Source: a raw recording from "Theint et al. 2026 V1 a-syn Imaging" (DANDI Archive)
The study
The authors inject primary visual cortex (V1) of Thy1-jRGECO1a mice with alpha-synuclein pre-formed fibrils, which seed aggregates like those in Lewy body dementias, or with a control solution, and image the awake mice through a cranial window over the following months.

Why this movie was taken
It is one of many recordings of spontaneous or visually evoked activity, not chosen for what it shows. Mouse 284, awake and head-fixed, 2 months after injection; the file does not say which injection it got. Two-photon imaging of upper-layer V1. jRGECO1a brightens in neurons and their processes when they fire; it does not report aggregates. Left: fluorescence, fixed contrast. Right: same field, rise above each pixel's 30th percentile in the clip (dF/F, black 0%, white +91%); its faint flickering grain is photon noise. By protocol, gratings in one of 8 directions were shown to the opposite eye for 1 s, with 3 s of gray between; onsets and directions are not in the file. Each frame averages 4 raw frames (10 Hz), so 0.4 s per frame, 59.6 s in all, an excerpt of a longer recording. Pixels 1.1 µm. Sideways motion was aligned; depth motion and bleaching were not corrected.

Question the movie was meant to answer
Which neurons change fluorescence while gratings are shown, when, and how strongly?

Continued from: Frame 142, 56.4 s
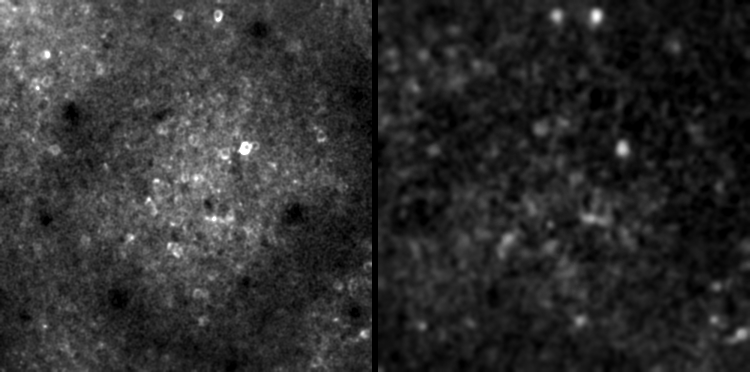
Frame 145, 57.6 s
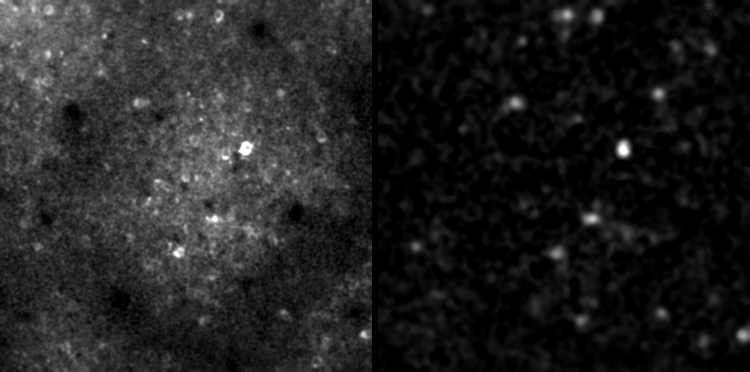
Shared drive ends after about a second while the brighter ringed cell completes another strong burst. It climbs from 56.4 s to the display ceiling at 56.8–57.2 s, when its dark nucleus is obscured, and is only slightly weaker at 57.6 s, so it probably keeps spiking past the end of the neuropil response. Its partner shows almost no rise.

This cell's strongest surges now form three pairs about 32 s apart: 5.2 and 37.2 s, 9.6 and 41.2 s, and 25.2–25.6 and 56.8–57.6 s. Eight directions at 4 s each take 32 s, so a fixed order would bring back each preferred direction at that spacing, and opposite directions at 16 s. Tuning to one or two neighbouring orientations is therefore the likeliest explanation, which makes my spontaneous alternatives at 37.2 and 41.2 s less likely. Smaller rises at other times show that it is not exclusive.

Neuropil stays raised through 57.2 s, then darkens as the upper-edge neuron fades. The soma above and left of the pair, rising since 56.8 s, persists, and an upper-right one strengthens, so each cell keeps its own time course.

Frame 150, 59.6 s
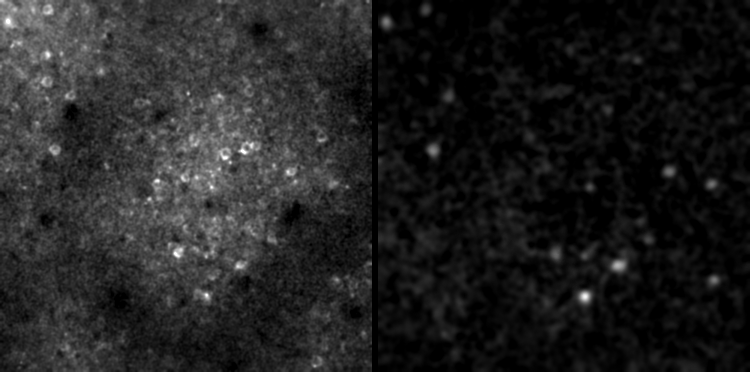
V1 falls from shared recruitment into near-silence, then sparse firing returns before the clip ends. By 58.0 s the brighter ringed cell has dropped from its burst to a weak rise while faint neuropil signal lingers in the centre and lower field. Spiking has probably stopped, and a loss of this size within 0.4 s is expected from the fast decay of jRGECO1a in these mice. By 58.8 s almost only one soma above the pair is raised.

At 59.2 s two upper-left-corner neurons and a lower soma flare. By 59.6 s these fade as two other lower somata become strongest, with weaker cells on both flanks, the left-flank neuron among them. The first lower soma's ring remains visible throughout its rise and fall, so real firing probably dominates there. This relay precedes the next expected recruitment, near 60.4 s, so it is probably spontaneous.

The clip now strongly supports grating-locked drive: a response appears in every 4 s cycle, and the set of responding neurons resembles the one 32 s earlier. Movement or arousal evoked by the gratings may add to the shared part, but would not readily choose the same cells eight cycles later. Nothing shows which injection was given.

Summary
Spiking in upper-layer V1 neurons admits calcium, which brightens jRGECO1a. In Thy1-jRGECO1a mice the signal then halves within about 0.11–0.18 s (PMC6181368), so most flares end within a frame or two of the spikes. Over this minute V1 alternated between near-silence and recruitment every 4 s. A response appeared in all fifteen cycles, rising about 0.4 s into each (0.4, 4.4, 8.4 s and so on). It was widest at 16.4, 24.8, 28.4, 40.4 and 56.4 s and weak or patchy near 12.4, 36.4, 44.4 and 48.4 s.

Neuropil brightened along with somata, consistent with shared input reaching many axons and dendrites, while large vessels stayed dark. Different neurons carried successive episodes. In the lulls, scattered cells fired briefly, as at 3.6, 18.0, 23.6, 35.6–36.0, 46.4 and 59.2–59.6 s. Quiet structures largely kept their outlines through each cycle, so depth motion, although uncorrected, is not the main source of the rhythm.

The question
The movie answers this largely, except for directions. The upper-edge neuron responded strongly in 11 of 15 cycles, and the lower-right-margin neuron in nearly all. The brighter ringed cell surged at 5.2, 9.6, 25.2–25.6, 36.4–37.2, 41.2 and 56.8–57.6 s. The strongest somata reach the display's +91% ceiling, so their true peaks are unknown; neuropil typically rises about 3–13%.

The responding population resembles itself best 32 s later (mean correlation 0.42, near or below zero at most other spacings) and next best at 16 s, as expected if eight directions at 4 s each ran in fixed order. Two other mice viewing gratings show the 4 s and 32 s recurrence; this mouse's later black-screen clips show no clear 4 s rhythm. Visual drive is therefore well supported. Directions, absolute tuning and the injection given cannot be determined.

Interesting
1. *Neighbours with different tuning.* The brighter ringed cell's surges pair up 32 s apart, while its dimmer neighbour was strong at 4.8 and 8.8–9.2 s, just before it, and did not repeat those responses 32 s later. Adjacent cells with different tuning are common in mouse V1, though similarity is weakly clustered (PMC4974656). I am fairly confident for the first cell, unsure for the second. Test: align responses to the stimulus log over many repeats.

2. *A neuron defined by what it omits.* The upper-edge neuron was weak or silent near 4.4, 20.8, 36.4 and 52.8 s, every 16 s, and strong in every other cycle. It may be broadly tuned but spare one orientation. Test: more directions and contrasts, with running and pupil tracked to remove arousal.

3. *A possible lull group.* Two lower somata and, more faintly at first, two upper-left-corner neurons are raised at both 0.0 and 59.2–59.6 s. They could be a co-active ensemble or coincidence. I am unsure which. Test: long recordings without gratings.

